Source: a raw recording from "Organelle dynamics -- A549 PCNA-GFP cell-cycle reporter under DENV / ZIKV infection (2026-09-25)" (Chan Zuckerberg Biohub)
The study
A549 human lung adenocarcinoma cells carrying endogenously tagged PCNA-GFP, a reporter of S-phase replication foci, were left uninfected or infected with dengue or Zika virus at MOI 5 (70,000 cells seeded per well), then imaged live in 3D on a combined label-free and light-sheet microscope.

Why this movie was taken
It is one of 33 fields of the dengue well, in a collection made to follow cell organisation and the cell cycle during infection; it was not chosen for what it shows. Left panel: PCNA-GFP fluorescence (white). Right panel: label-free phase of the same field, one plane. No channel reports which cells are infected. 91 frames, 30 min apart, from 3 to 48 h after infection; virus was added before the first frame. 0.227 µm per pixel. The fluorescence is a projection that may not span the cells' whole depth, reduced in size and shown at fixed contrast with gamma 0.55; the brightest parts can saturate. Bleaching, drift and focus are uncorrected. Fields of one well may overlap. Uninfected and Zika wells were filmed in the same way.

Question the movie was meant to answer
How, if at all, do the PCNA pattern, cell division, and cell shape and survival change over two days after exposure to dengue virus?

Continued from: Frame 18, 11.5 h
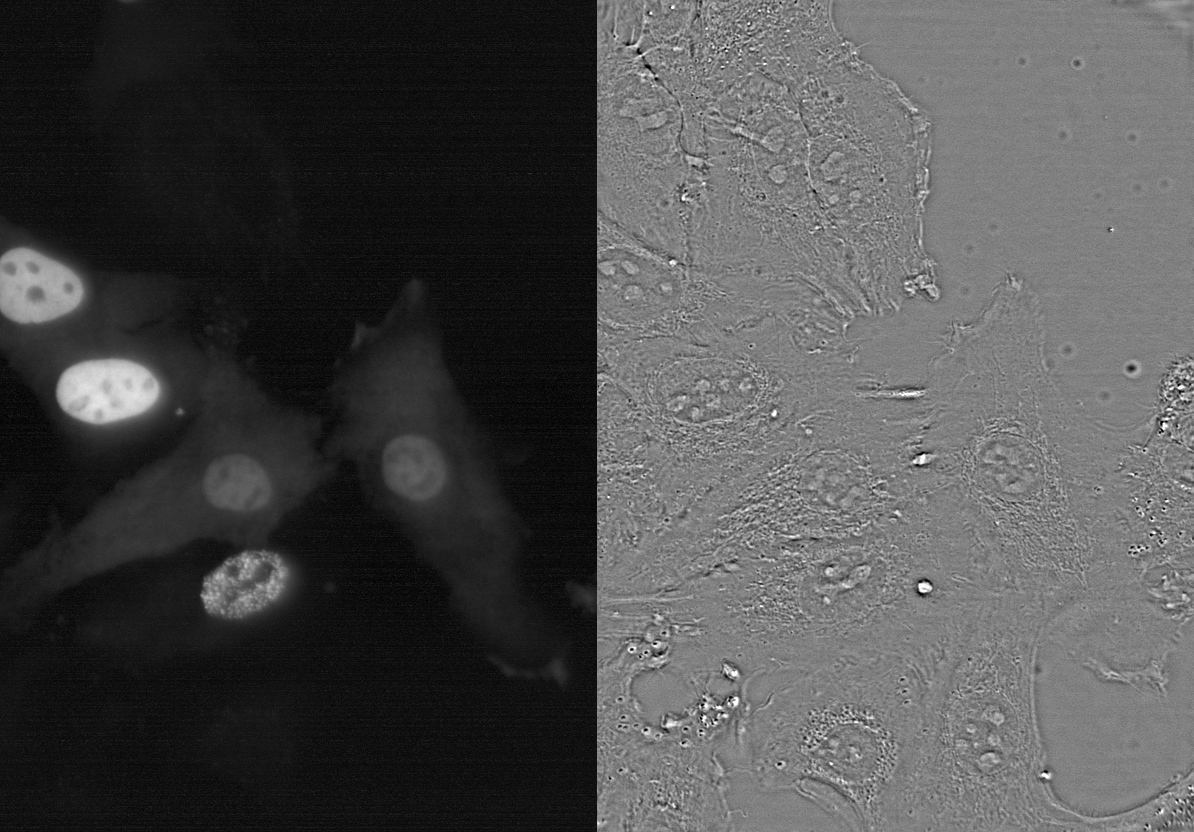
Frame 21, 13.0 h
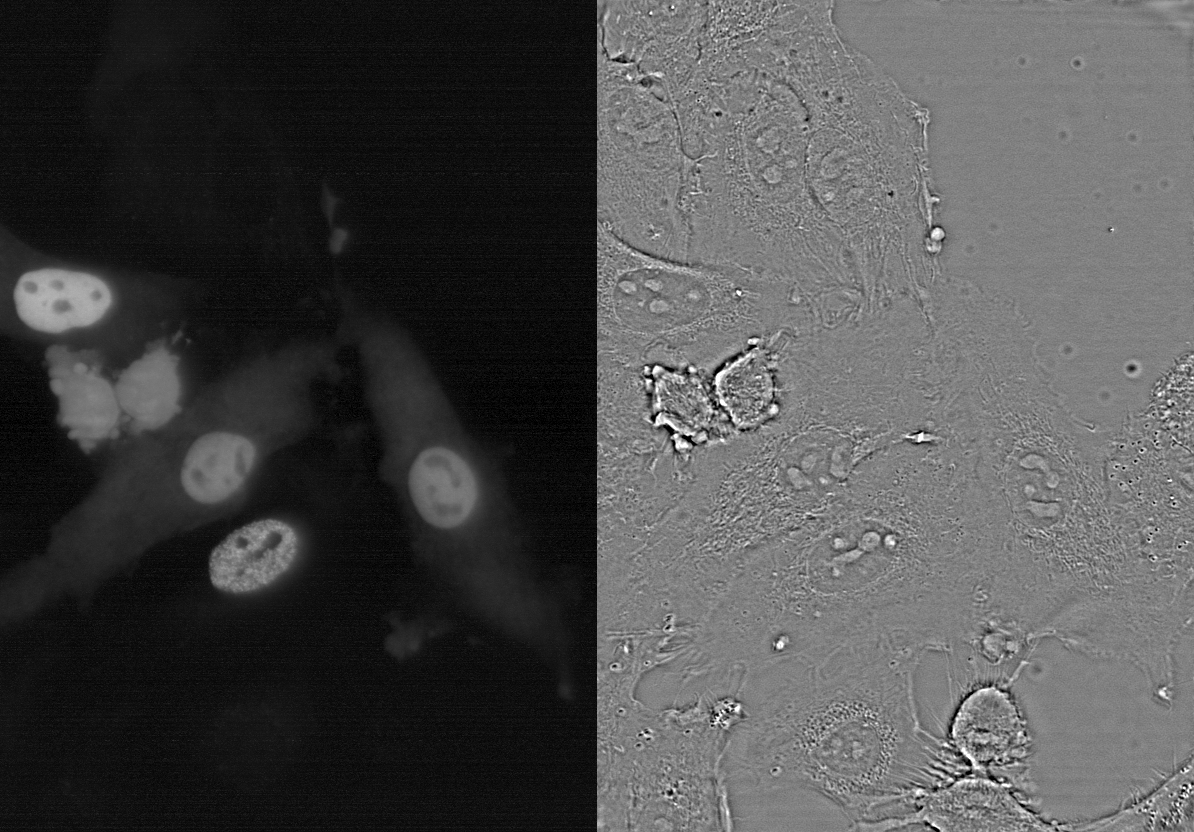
The cell that had just finished replication divides, entering mitosis about 2 h after it reached G2, against roughly 5.5 h in its neighbour. Both are permissive for division, and such spread can be ordinary variation. Its envelope is intact at 12.0 h. By 12.5 h the cell has rounded on retraction fibres and PCNA, released from the nucleus, fills it evenly, so each region dims. By 13.0 h it has cleaved into two blebbing daughters.

A cell with little PCNA-GFP near the open substrate probably divides too: it loses visible nucleoli and contracts at 12.5 h, then forms two rounded bodies joined at a narrow waist. Rounding before death is less likely but cannot yet be excluded.

The S-phase daughter's foci become more numerous and densely packed, consistent with more origins firing in early S. The newest daughters' nuclei grow and accumulate PCNA without foci, as expected in G1. No death is evident, and infection remains unread.

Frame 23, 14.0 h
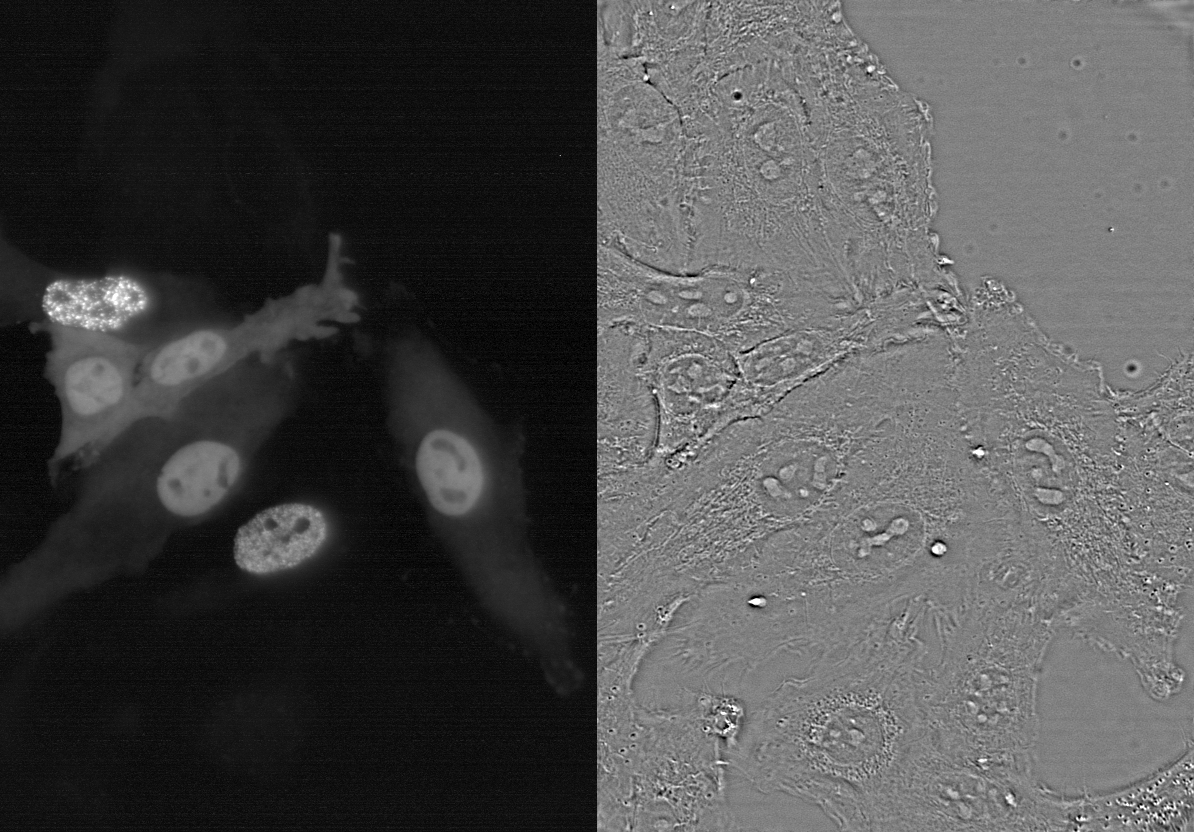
The upper diffuse nucleus starts replicating, so it was in G1, not G2. Its PCNA is smooth at 13.5 h, but by 14.0 h it is concentrated in many bright foci outside the nucleoli, consistent with synchronous origin firing and clamp loading. Widespread repair foci are less likely, though the foci cluster unevenly toward one end. Since it was already diffuse at 3 h, its G1 lasted at least 10.5 h, against about 5.5 h in the earlier daughter; ordinary variation could explain this. The nucleus also narrows and indents, perhaps squeezed as its neighbours spread.

The latest daughters regain nuclear PCNA and visible nucleoli by 13.5 h, while their edges still bleb. By 14.0 h they have flattened, and one drives a long protrusion toward open substrate.

The PCNA-poor cell did divide: two attached daughters, each with nucleoli, replace the rounded bodies, which argues against death. The earlier S-phase daughter keeps fine foci about 3 h after entry, and the 10.5 h daughters remain in G1.

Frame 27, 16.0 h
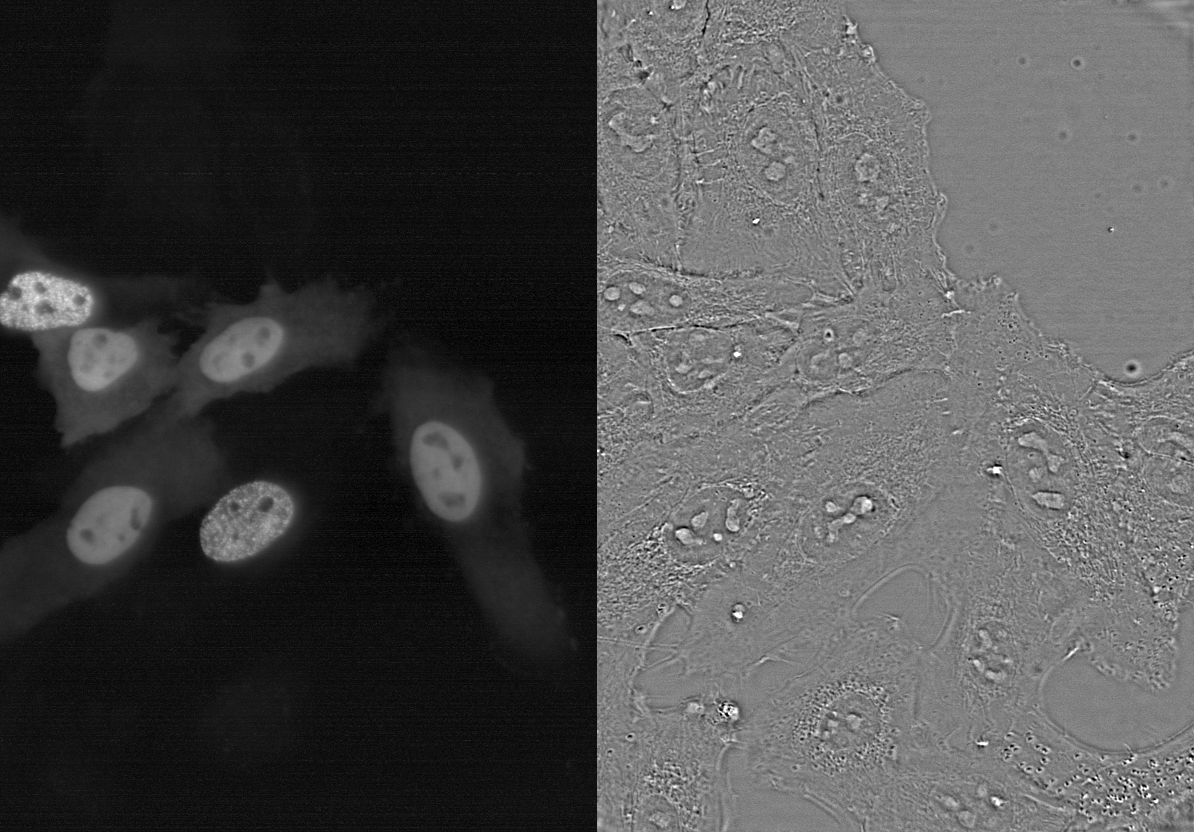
Two cells continue replicating while the other PCNA-bright cells prepare in G1. In the upper cell, the uneven foci of 14.0 h give way within an hour to densely packed, finer foci throughout the nucleus outside the nucleoli. This is probably many more origins firing in early S, and the fuller coverage further weakens the repair explanation. Its nucleus also rounds out by 14.5 h, so the indentation was temporary. The earlier S-phase daughter still has dense fine foci about 5 h after entry, without late-S clusters; early S is lengthy, and nothing indicates a stall.

The 13.0 h daughters spread and their cytoplasmic PCNA dims, consistent with flattening and continued import. The cytoplasmic neck between them narrows and has largely parted by 16.0 h as they move apart. The 10.5 h daughters still lack foci after 5.5 h in G1; one migrates away, drawing in its rear. A gap also opens among neighbouring PCNA-poor cells, probably as they pull apart. No cell dies.

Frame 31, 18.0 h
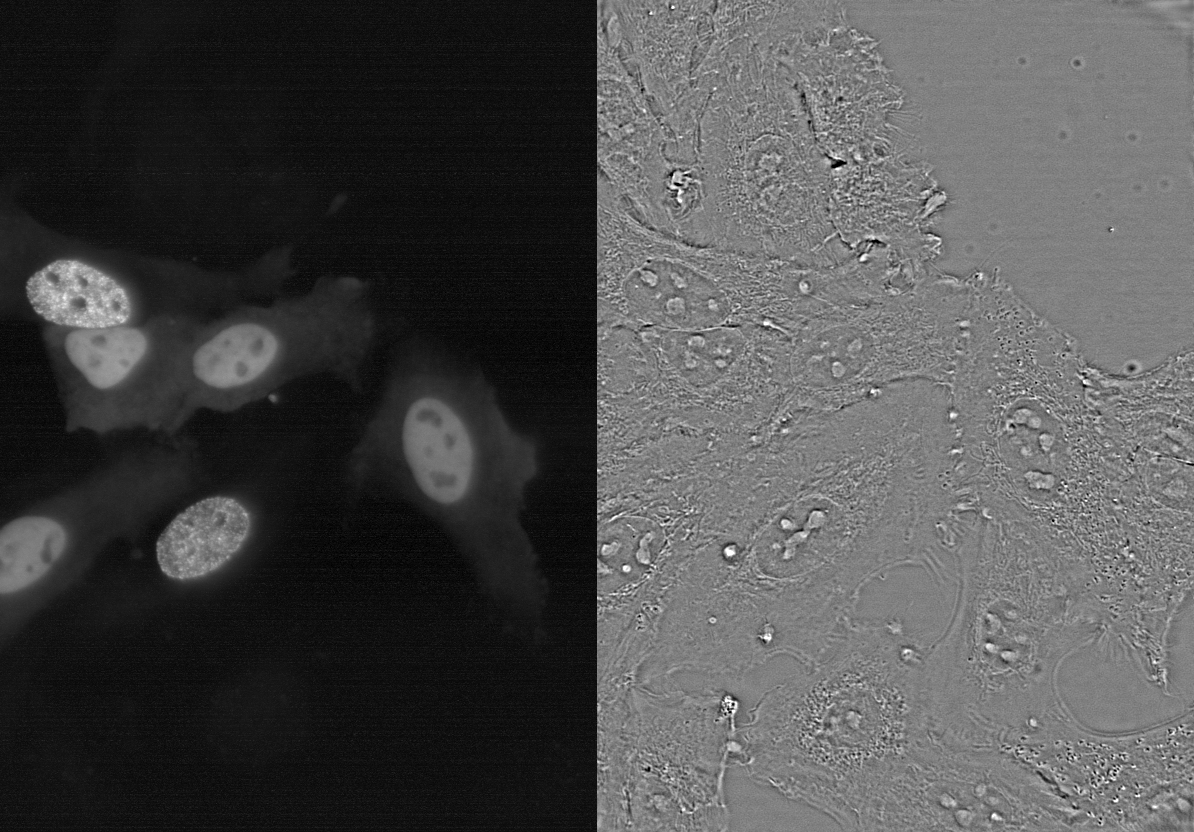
A PCNA-poor cell at the upper free edge probably divides, adding evidence that mitosis remains open about 18 h after virus exposure. Its nucleoli fade by 17.0 h, and by 17.5 h it has rounded on a fan of retraction fibres. By 18.0 h two ragged, flattening bodies occupy the site with a dark cleft between them, suggesting rapid cleavage and re-spreading. Reattachment without division is less likely but remains possible until two nuclei are clear.

The earlier S-phase daughter, about 7 h after entry, retains dense foci and gains a more continuous rim of foci, consistent with moving toward mid S. The upper replicating nucleus also shows slightly coarser clusters and some rim foci, while the cell migrates further into view.

The 10.5 h and 13.0 h daughters remain without foci, consistent with G1; 7.5 h is not an evident arrest. One daughter's nucleus flattens beside the upper replicating nucleus, probably through crowding. No cell clearly dies.

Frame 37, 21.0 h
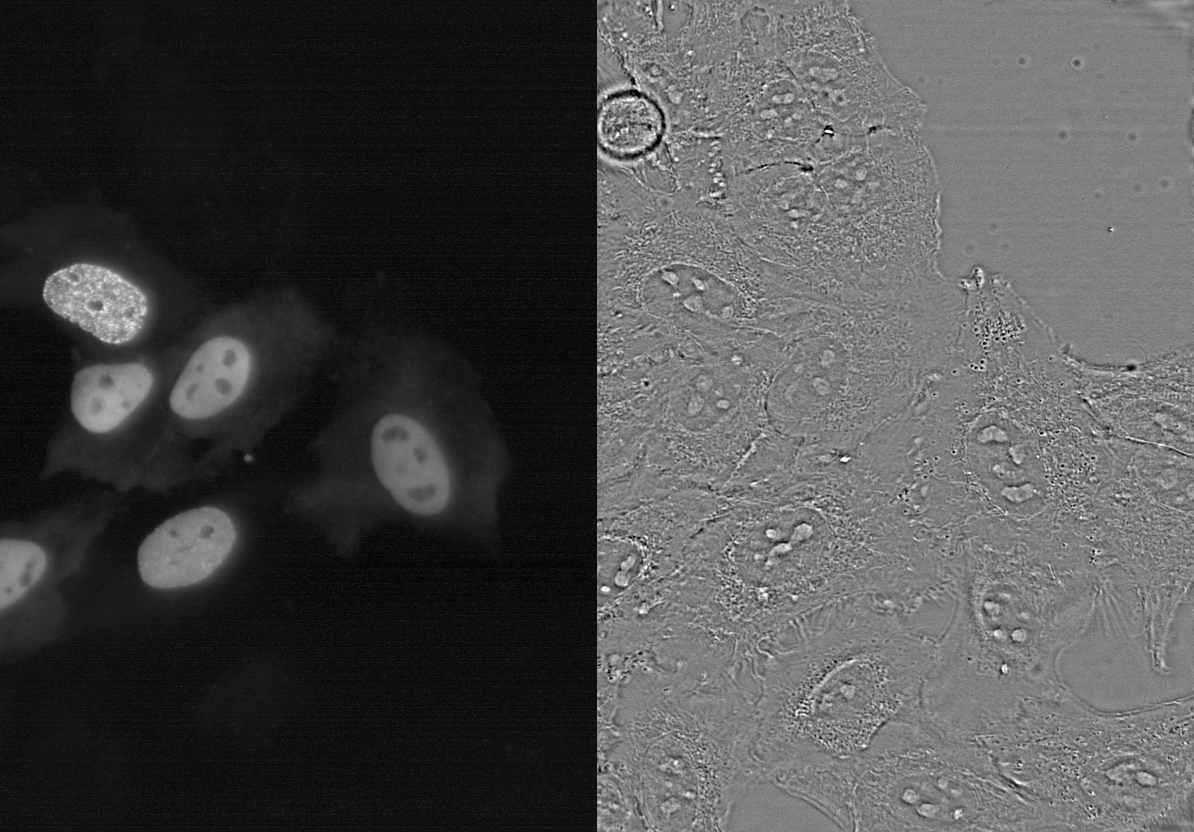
The earlier S-phase daughter completes most of its replication, so S phase is not blocked in it. Its foci coarsen at 18.5–19.0 h, thin out by 19.5 h and largely disperse by 20.0 h as PCNA refills the nucleoplasm. A few weak points remain, probably final replication sites or repair. S phase lasted about 9 h; its late-S clusters were less conspicuous than its predecessors'. The upper nucleus gains coarser, brighter clusters and a clearer rim lining, consistent with mid S moving toward late S. The remaining bright nuclei still lack foci, consistent with G1.

PCNA-poor cells keep dividing at the upper free edge. The two bodies of 18.0 h each show nucleoli by 18.5 h, confirming that division. Beside them a second cell contracts on retraction fibres at 18.5 h and by 19.0 h has cleaved into two ragged, re-spreading bodies; four nuclei with nucleoli lie there by 19.5 h.

Nearby, two rounded bodies appear together at 19.0 h, perhaps another division. By 19.5 h one blebbing cell has re-spread there, but a refractile round cell persists to 21.0 h without doing so. Prolonged mitosis, detachment or early death could explain this, and its infection status is unknown.

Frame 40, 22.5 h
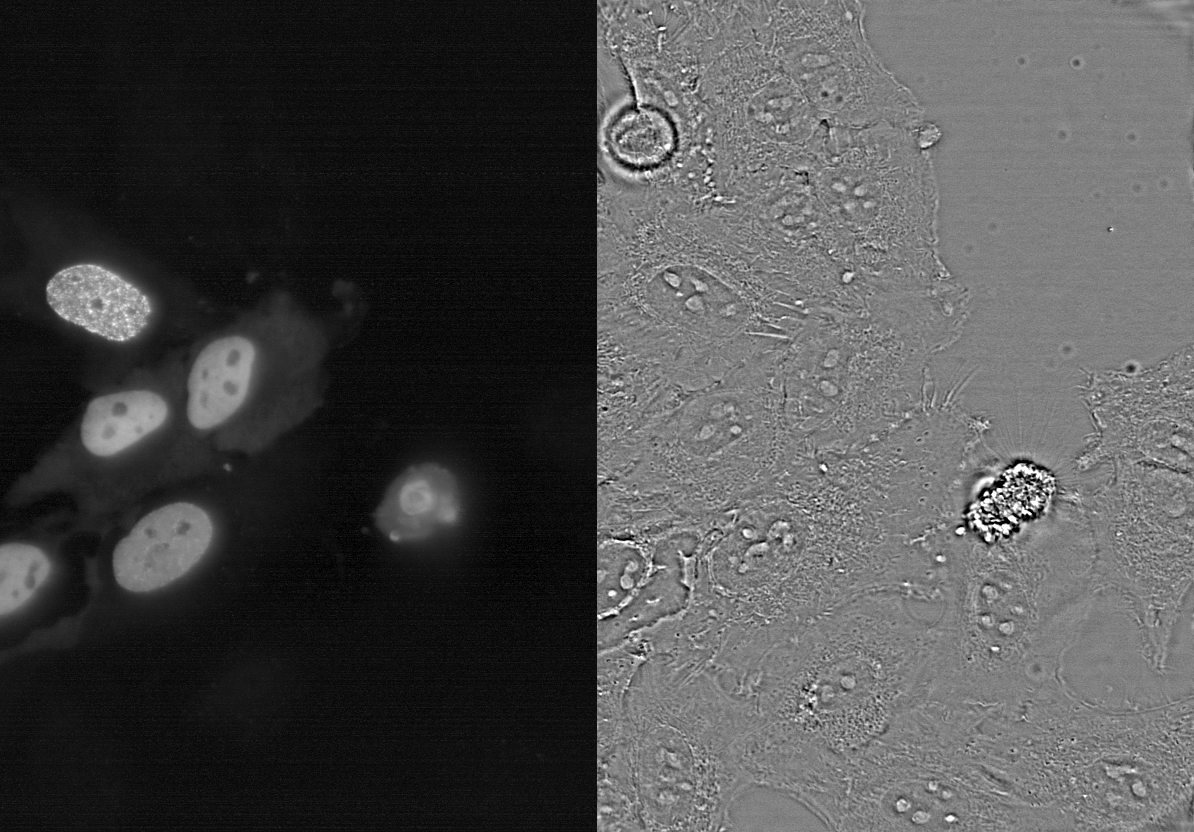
The first clear death is under way. The dying cell, beside the open substrate, is one of the two daughters born at 10.5 h, and it had spent about 11 h in a G1-like state without ever showing foci. It collapses within about 1.5 h. At 21.5 h its edge pulls in with many blebs while PCNA is still nuclear and the nucleoli remain visible, so contraction precedes envelope breakdown, unlike the mitoses here. By 22.0 h the nucleus is shrunken and irregular. By 22.5 h a small PCNA ring sits in a blebbing, granular body, suggesting condensed chromatin that excludes PCNA. PCNA-GFP is retained, which favours apoptosis over early lysis. Dengue is one possible cause, but stress or background death fits equally well.

Its sister, now at the left margin, develops round, PCNA-poor spaces in its cytoplasm from 21.5 h, and its edge then withdraws. These could be vacuoles or tears in a retracting lamella; its nucleus looks intact.

The round cell still does not re-spread, making normal mitosis less likely. The upper nucleus keeps replicating. The recent G2 entrant keeps a few weak points in its nucleus and at its rim, so late-finishing sites or repair foci may linger there.

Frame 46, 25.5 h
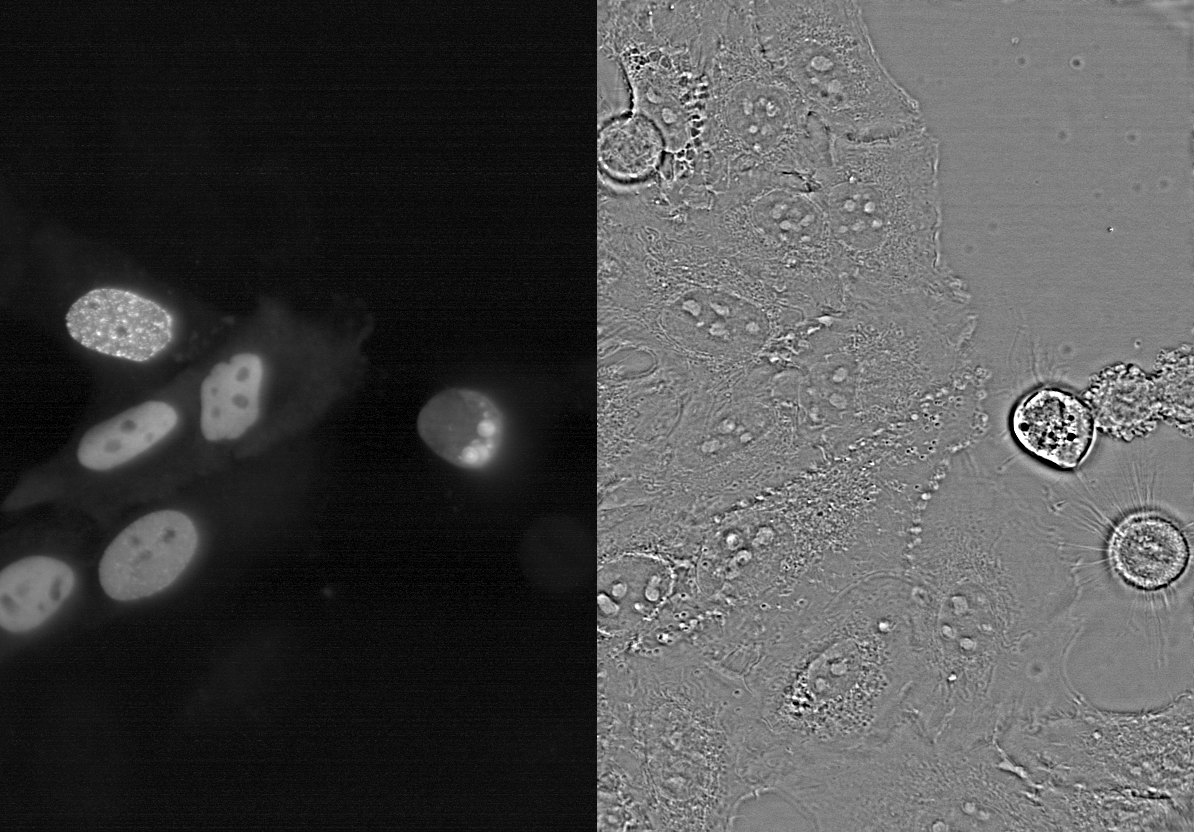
The dying cell completes a collapse typical of apoptosis. Its PCNA breaks up into several blobs by 23.0 h, blebbing subsides by 23.5 h, and from 24.0 h it stays a smooth, round body with bright PCNA globules crowded at one side, probably nuclear fragments. Diffuse PCNA-GFP remains, so the membrane has probably not yet ruptured.

Division continues beside it. A PCNA-poor neighbour rounds at 24.5 h and forms two ragged bodies by 25.0 h, consistent with rapid cleavage. Another has rounded by 25.5 h on radial retraction fibres with dim, even PCNA, probably in mitosis. A third, at the lower margin, condenses its chromatin into coarse threads at 24.0 h, contracts onto retraction fibres at 24.5 h and re-spreads by 25.0 h; it entered mitosis and probably divided partly out of view.

The upper nucleus, about 11.5 h into S phase, still has bright clusters and rim foci, so it is still replicating. The other bright nuclei do not divide. The spaces in the cell at the left margin largely close, favouring temporary lamella tears over lethal vacuolation. The persistent round cell never re-spreads, and its neighbour becomes vacuolated by 25.0–25.5 h, perhaps from stress.

